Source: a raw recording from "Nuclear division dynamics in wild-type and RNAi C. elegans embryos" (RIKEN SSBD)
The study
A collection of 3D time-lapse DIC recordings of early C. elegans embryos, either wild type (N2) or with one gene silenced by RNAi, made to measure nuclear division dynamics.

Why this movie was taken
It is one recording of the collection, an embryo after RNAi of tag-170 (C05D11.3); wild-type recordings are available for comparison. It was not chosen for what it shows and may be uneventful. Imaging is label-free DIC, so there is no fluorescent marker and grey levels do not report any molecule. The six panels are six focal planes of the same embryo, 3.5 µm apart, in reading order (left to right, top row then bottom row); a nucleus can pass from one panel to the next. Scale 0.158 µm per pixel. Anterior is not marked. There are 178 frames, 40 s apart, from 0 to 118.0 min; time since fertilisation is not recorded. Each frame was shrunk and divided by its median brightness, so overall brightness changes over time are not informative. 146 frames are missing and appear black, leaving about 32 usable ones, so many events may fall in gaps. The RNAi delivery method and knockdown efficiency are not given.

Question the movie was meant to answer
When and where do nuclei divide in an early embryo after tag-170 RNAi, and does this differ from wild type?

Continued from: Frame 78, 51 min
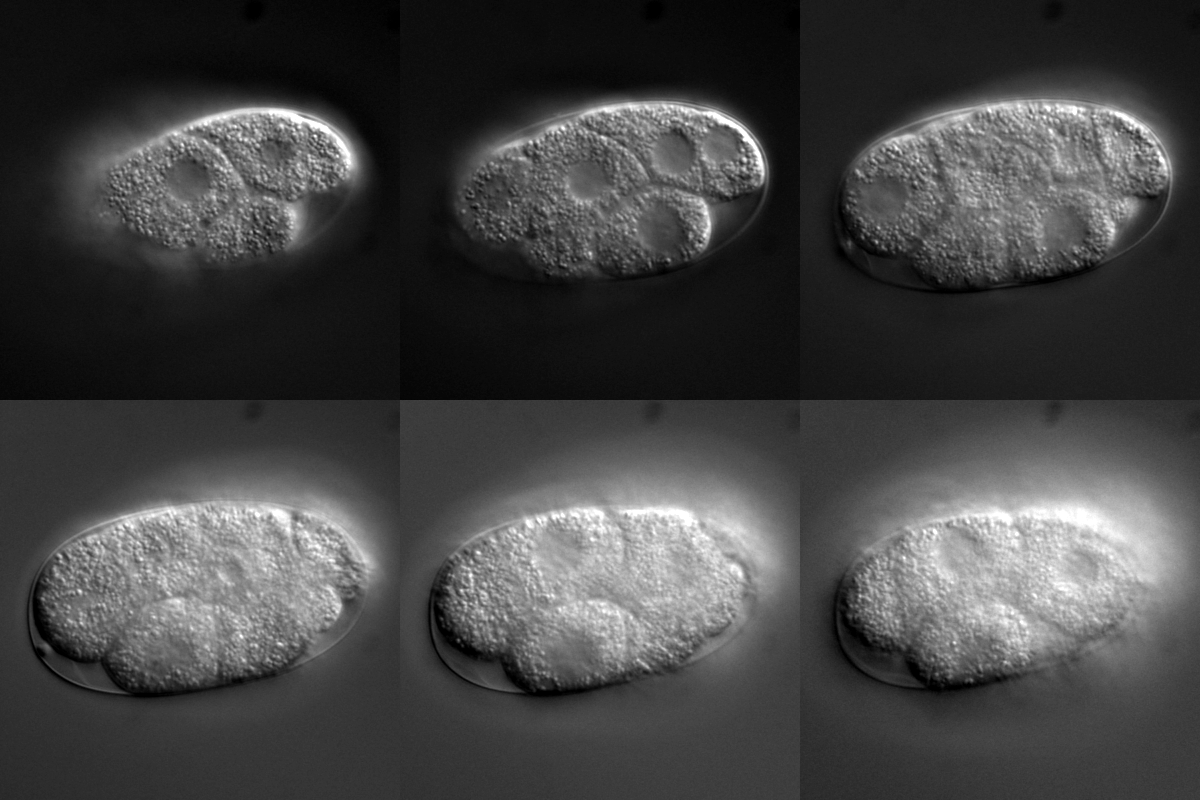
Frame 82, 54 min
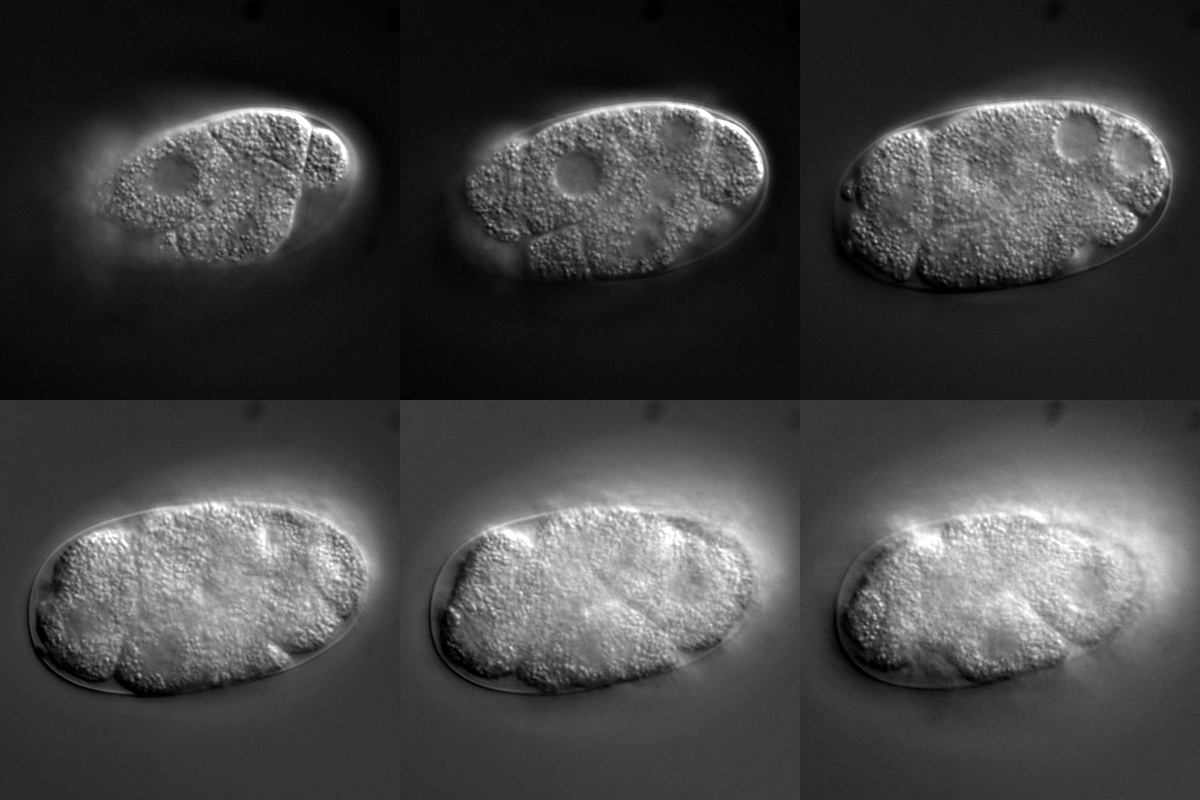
The four AB granddaughters have entered mitosis nearly together, while the slower lineages stay in interphase. Within about two minutes, the round nuclei of the anterior cell, the deep cell beneath MS and the two dorsal-flank cells disappeared or gave way to vague clear patches, which suggests envelope breakdown. The nuclei assigned to MS, E and P3 remain crisp, and a deep posterior one, probably C's, persists faintly. In wild type, too, AB cells share a fast clock and cycle ahead of these lineages.

The domed AB cell's rounding at 51 min now looks premitotic. The anterior cell has stretched across the embryo into the empty dorsal pocket, perhaps through spindle elongation, but no daughter nuclei or certain furrow are visible.

The E and P3 nuclei lie about one plane deeper while that of MS has not moved, so crowding by dividing AB cells, not focus drift, probably displaced them. A straight membrane now bounds the small tip cell in shallow planes, making a binucleate cell there less likely.

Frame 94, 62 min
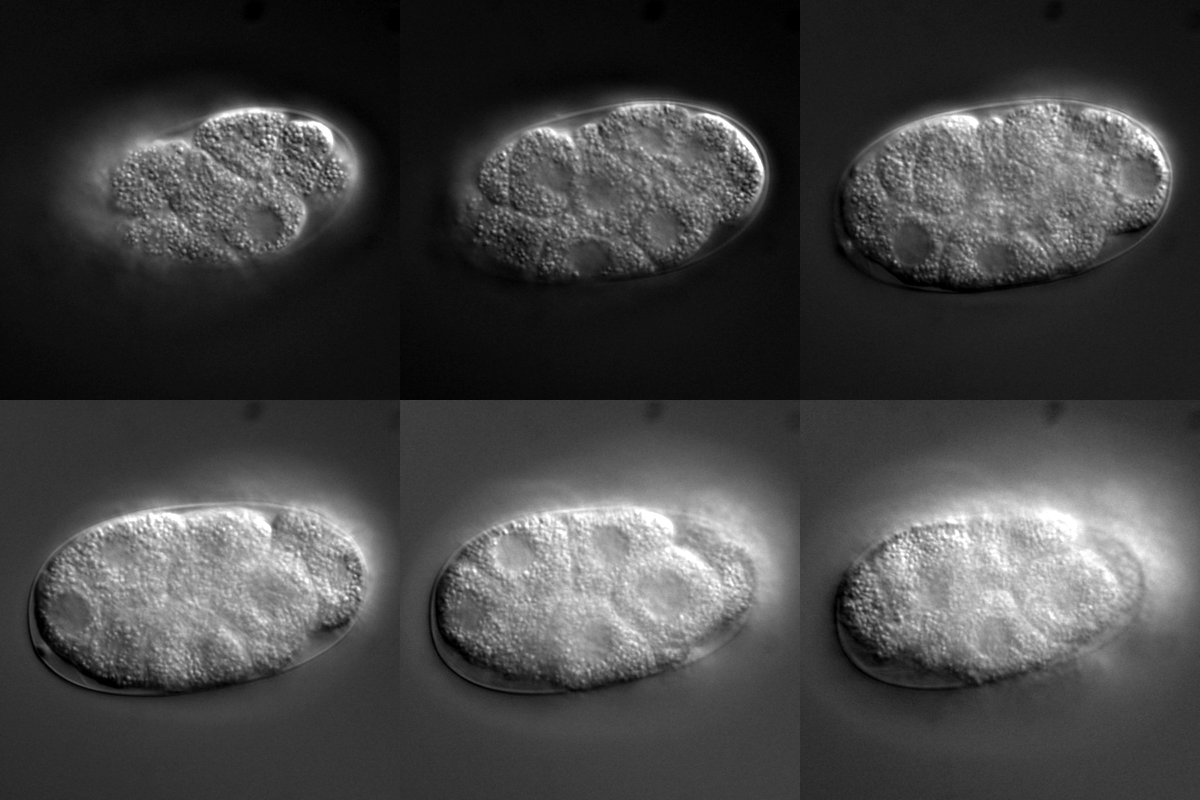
The AB lineage has finished its third round of division, and MS and E have now followed it into mitosis. At least seven small, smooth nuclei occupy the anterior and dorsal regions and the deep planes, where most AB nuclei had vanished or blurred at 54 min. New membranes and clefts separate several of them. This matches about eight AB descendants, with the last nucleus hard to resolve, and confirms that the loss at 54 min was envelope breakdown.

The large nuclei of MS and E have gone, leaving vague clear patches along their flank. These could be spindle regions or re-forming daughter nuclei, so whether either division is complete is uncertain. P3 keeps a crisp nucleus at the posterior tip. Deep beside it, the presumed C cell has rounded around an enlarged, clear nucleus, probably nearing mitosis.

The order AB, then MS and E, with C and P3 lagging, resembles wild type, where cell-cycle length differs by lineage. These frames give no clear sign of failed segregation or cytokinesis.

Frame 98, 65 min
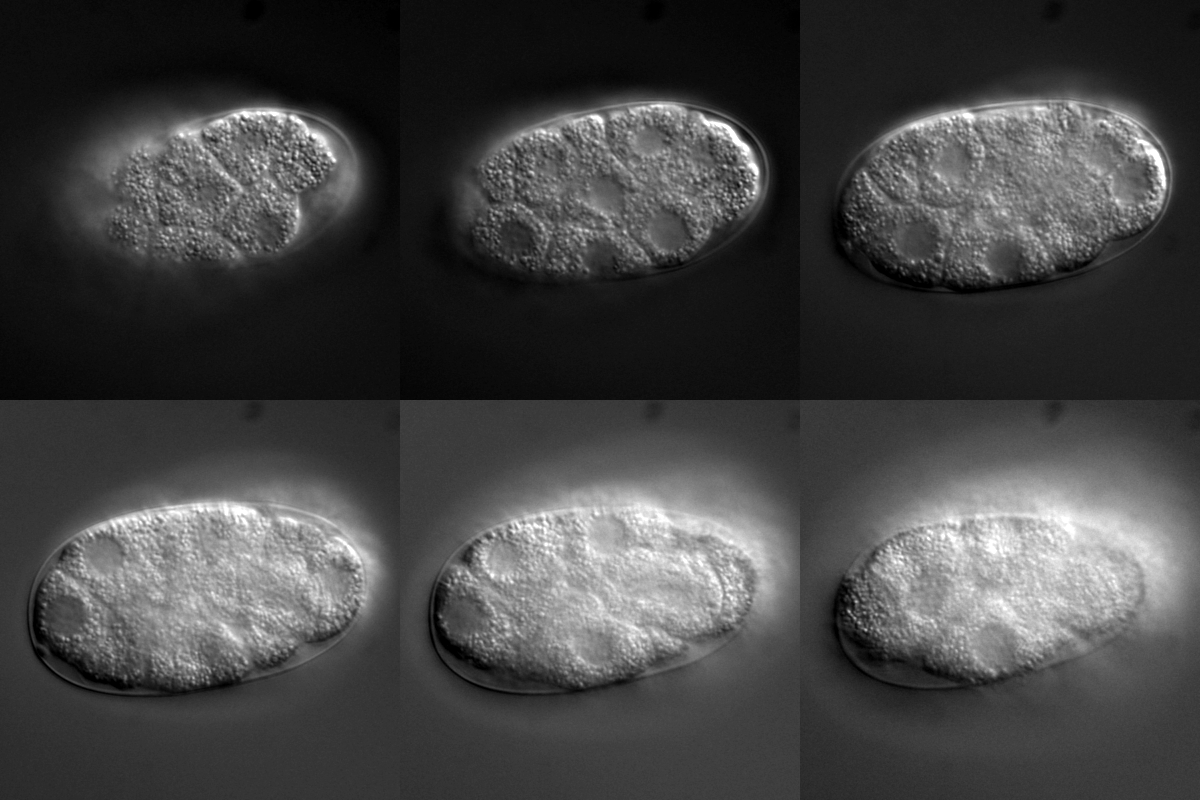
The presumed C cell has now entered mitosis, while MS and E appear to be finishing theirs. C's large, round nucleus was still clear at 63 min but gone by 64 min, replaced by a long, granule-poor zone that persists at 65 min and runs roughly along the embryo's long axis. This suggests envelope breakdown followed by growth of a spindle that excludes yolk granules, and confirms that C's earlier rounding was premitotic. Chromosomes, separated daughter nuclei and a furrow cannot be seen.

On the flank held by MS and E, small, smooth nuclei have emerged from the vague patches, including a pair toward the posterior that is probably E's daughters. MS's daughters are harder to tell from neighbouring AB cells. Those patches were therefore probably late mitotic or re-forming nuclei.

The AB nuclei look larger and sharper, as in interphase, and P3 keeps its nucleus. With C following MS and E while P3 waits, the wild-type-like order continues after this RNAi.

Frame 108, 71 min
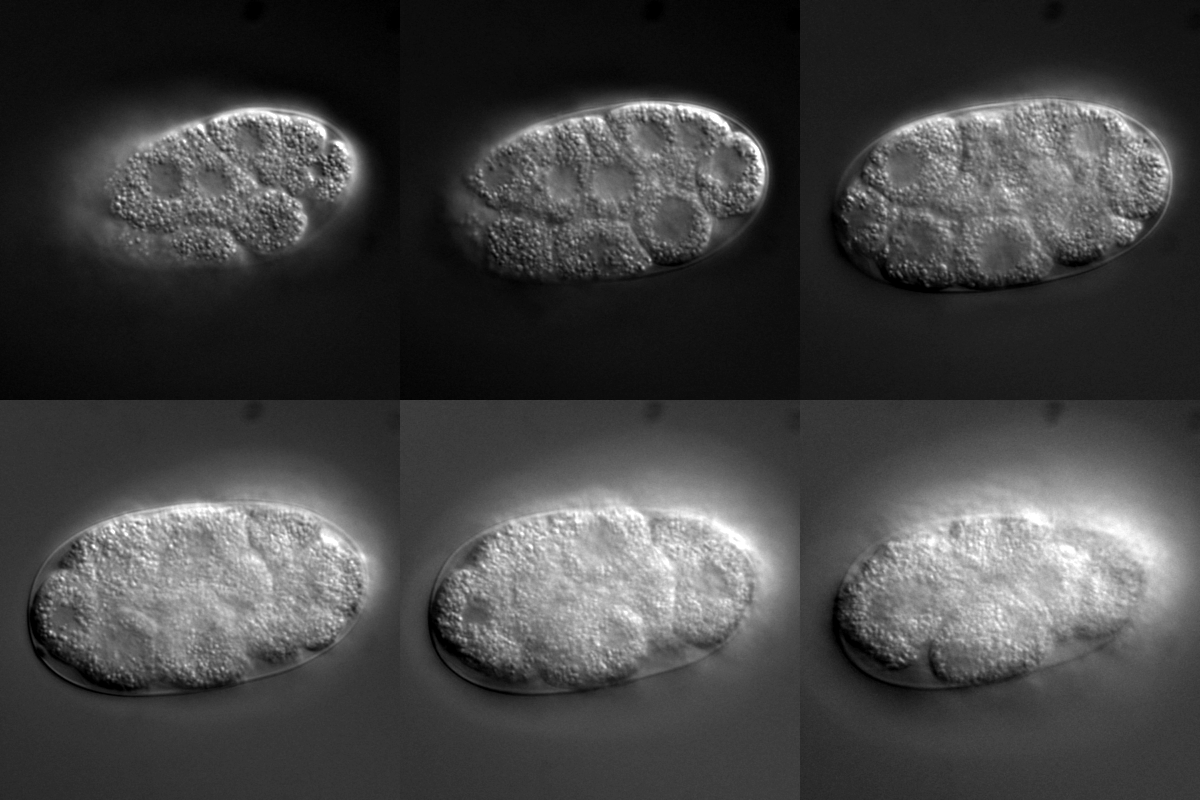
The presumed C cell has divided, and the AB cells are entering their fourth division round. In the deep posterior region, a membrane now crosses where C's long granule-poor zone lay. The cell on its posterior side holds a vague clear area, probably a re-forming daughter nucleus, which supports reading that zone as a spindle. The anterior daughter is harder to resolve.

Several deep AB nuclei that were distinct at 65 min have vanished or blurred, and one cell on the lower flank has become a granular dome set off by clefts. This suggests envelope breakdown and mitotic rounding, although depth blur hides the spindles. A shallower cell on that flank has rounded around a large, still-clear nucleus, so it may be in prophase.

The nucleus assigned to P3 now appears in a shallower plane within a rounded tip cell. C's elongation and the crowded shell probably displaced it. P3 therefore seems still undivided, continuing the wild-type-like order.

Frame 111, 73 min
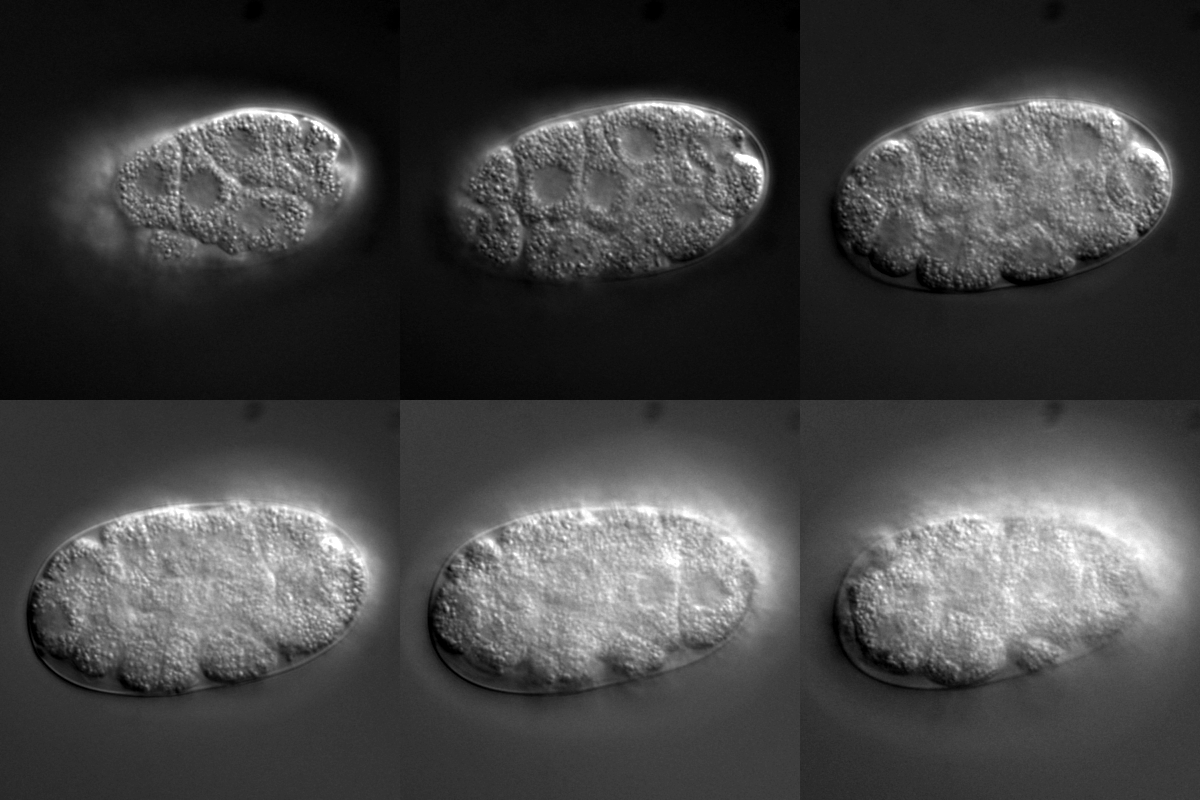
Most of the AB cells are now dividing as a near-synchronous group, and their furrows are reshaping the embryo. The dorsal flank, opposite MS and E, first smoothed as its nuclei vanished or blurred, then broke into a row of rounded lobes separated by clefts. At depth, two lobes lie where there was one granular dome, and new boundaries divide the anterior end. This fits spindle elongation followed by contractile-ring furrowing, which supports the earlier reading of premitotic rounding, although the spindles are hidden and some clefts may be incomplete. The shallow cell thought to be in prophase has flattened, and its clear zone is smaller and vaguer.

P3 has probably entered mitosis: its round nucleus shrank to a narrow clear zone and is no longer distinct. A notch indents the tip region, but a similar one existed earlier, so cleavage into D and P4 is unproven.

Nuclei assigned to the MS and E daughters stay crisp. Clear zones now flank the deep posterior membrane, probably C's two re-forming nuclei, so lineage-specific timing still resembles wild type.

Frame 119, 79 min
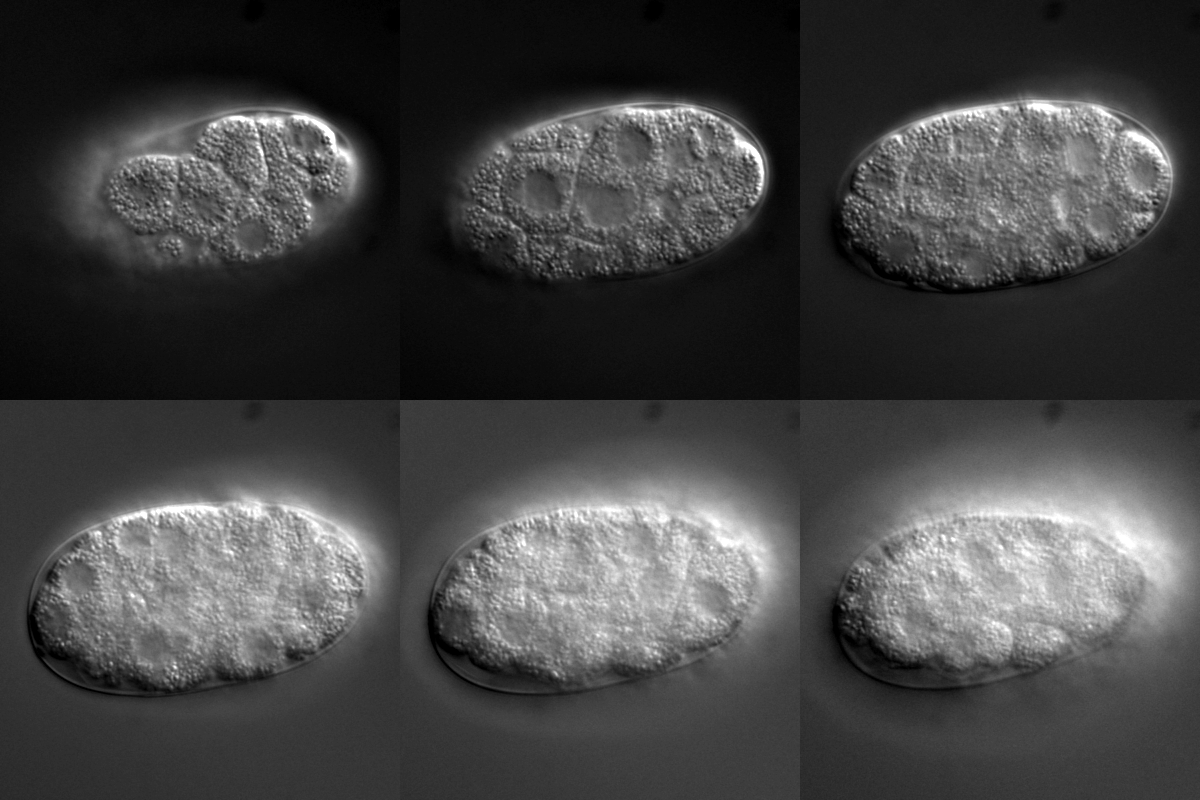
The AB cells are leaving their fourth division, and their daughters are rebuilding nuclei and spreading back against one another. Along the dorsal flank, the row of lobes has merged into a smoother outline in the middle planes. Clear nuclei now lie beneath it, where the cytoplasm had been granular or vague. This supports completed mitoses followed by falling cortical tension and renewed adhesion.

P3 has divided, probably into D and P4, which completes the set of founder cells. By 75 min a deep notch separated two rounded cells at the posterior tip, each with its own clear zone. By 79 min each holds a small nucleus, one of them a plane or two shallower, inside a cell with a recognisable boundary.

The two presumed MS daughters have larger nuclei, a clear membrane between them and domed surfaces in the shallowest plane, so they may be next to divide. The nuclei assigned to E's daughters persist, with no clear ingression yet. The embryo is probably near 24 cells, still in a wild-type-like order.

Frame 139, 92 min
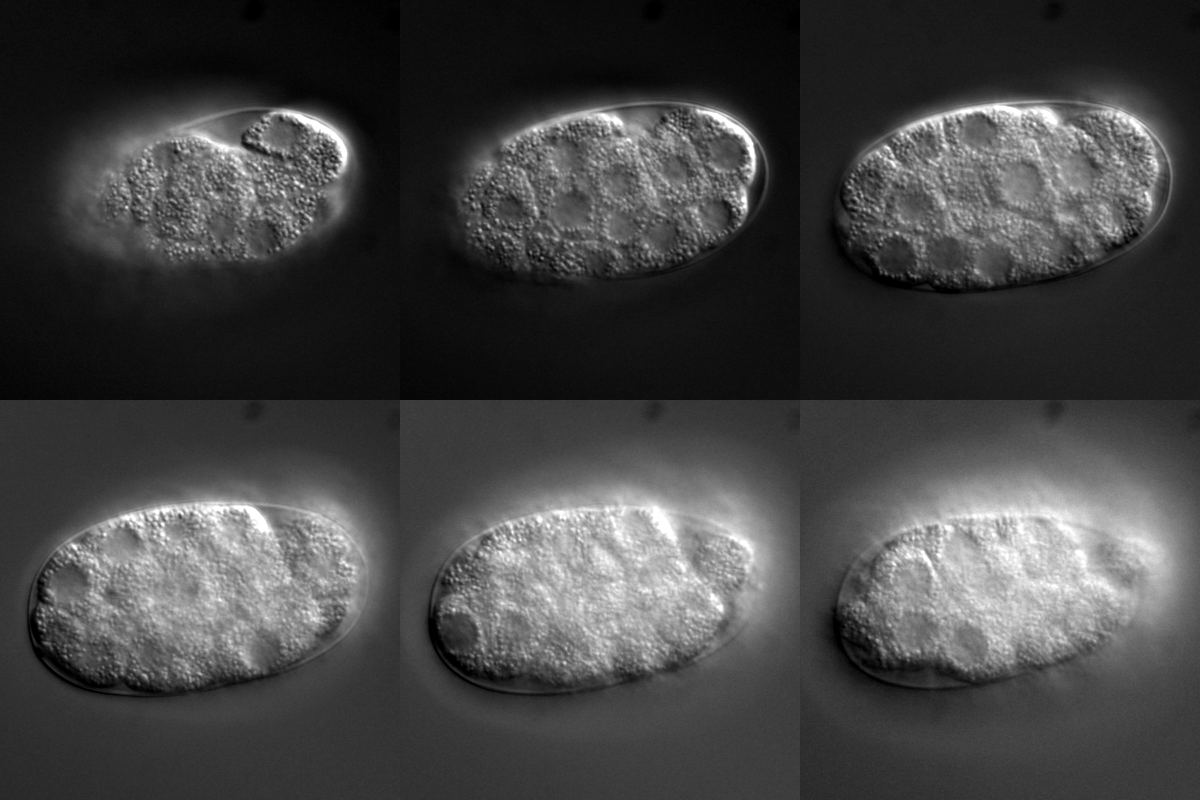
The E lineage is probably starting gastrulation, while the MS daughters have probably divided within this 13-minute gap. The two large nuclei assigned to MS daughters have given way to several smaller, crisp nuclei along that flank, fitting the earlier prediction, although no spindles were sampled. The AB regions also hold many smooth, round nuclei, so most AB cells are probably in interphase.

The nuclei of Ea and Ep, still large and separated by a membrane, have moved inward unequally. Ea's lies about 5 µm farther from the ventral surface than at 80 min and one focal plane (3.5 µm) deeper, near the embryo's centre, while Ep's has shifted only slightly. A deep cleft has opened over them near the posterior third, visible through most planes, and a nucleated cell on its posterior side projects forward as a lobe in the shallowest plane. In wild type, gastrulation begins at the 26-cell stage as apical actomyosin contractions draw Ea and Ep inside, and neighbours including P4 and MS descendants extend over them (PMC3583717). This movie fits that process, but DIC cannot show the contraction, and rounding of recently divided neighbours may have deepened the cleft.

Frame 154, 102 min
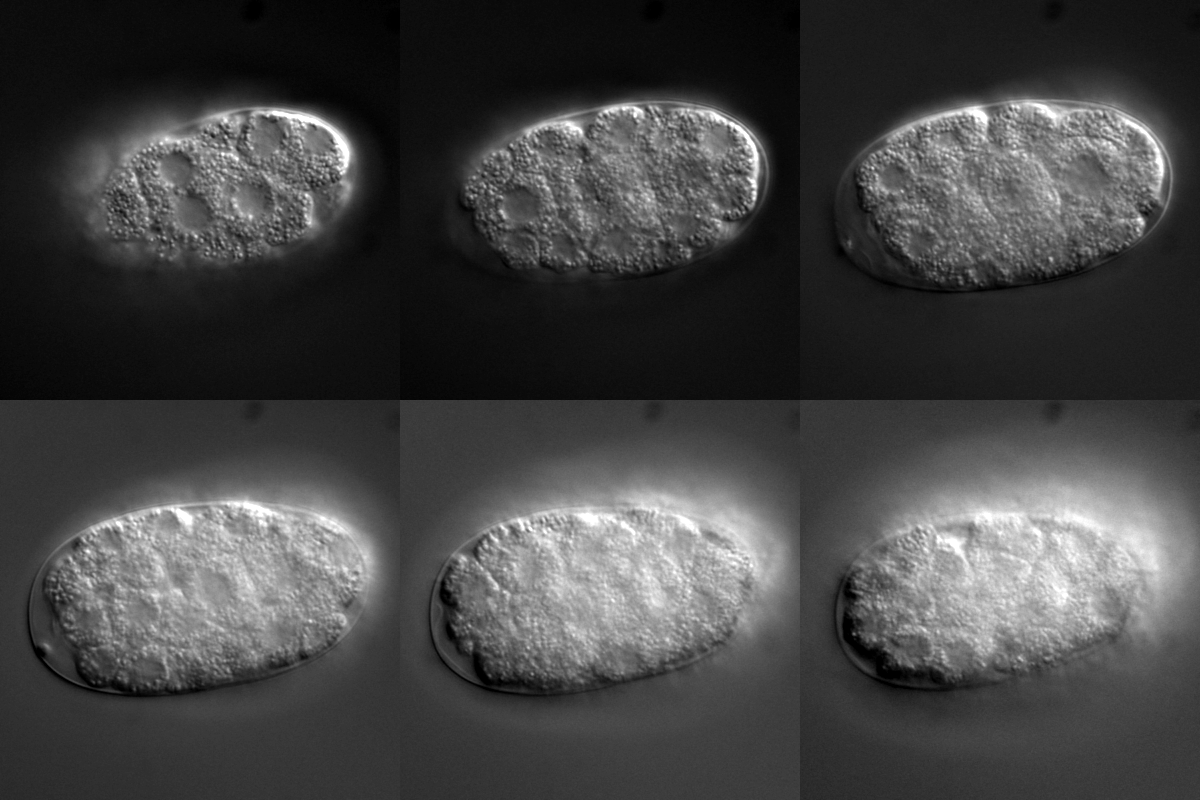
The AB descendants are finishing another round of mitosis, while the ventral cleft has closed as cells moved together over it. The row of round nuclei beneath the dorsal flank has left its plane. Small rounded cells with faint, re-forming clear zones now lie in the planes on either side of it, as expected of daughters separated across the embryo's depth. Other AB regions are granular or vague, so some spindles may persist. Their envelopes broke down within this unsampled interval, between 20 and 30 min after the previous AB round, in keeping with the lengthening cycles of wild type. Large, crisp nuclei in the shallowest plane mark cells still between divisions.

Where the cleft lay, small rounded cells now meet at shallow notches, and the projecting posterior lobe has merged into the surface. Beneath this cover Ep keeps a large, clear nucleus. The clear nucleus most likely to be Ea's lies one plane deeper than at 92 min, and a broad, vague zone is left above it. Covered, deepening E nuclei make internalisation probable, although this one could already be a daughter nucleus and no membrane marker confirms the boundary. The anterior cells have withdrawn from the shell, probably as mitotic tension and inward movements compact the embryo.

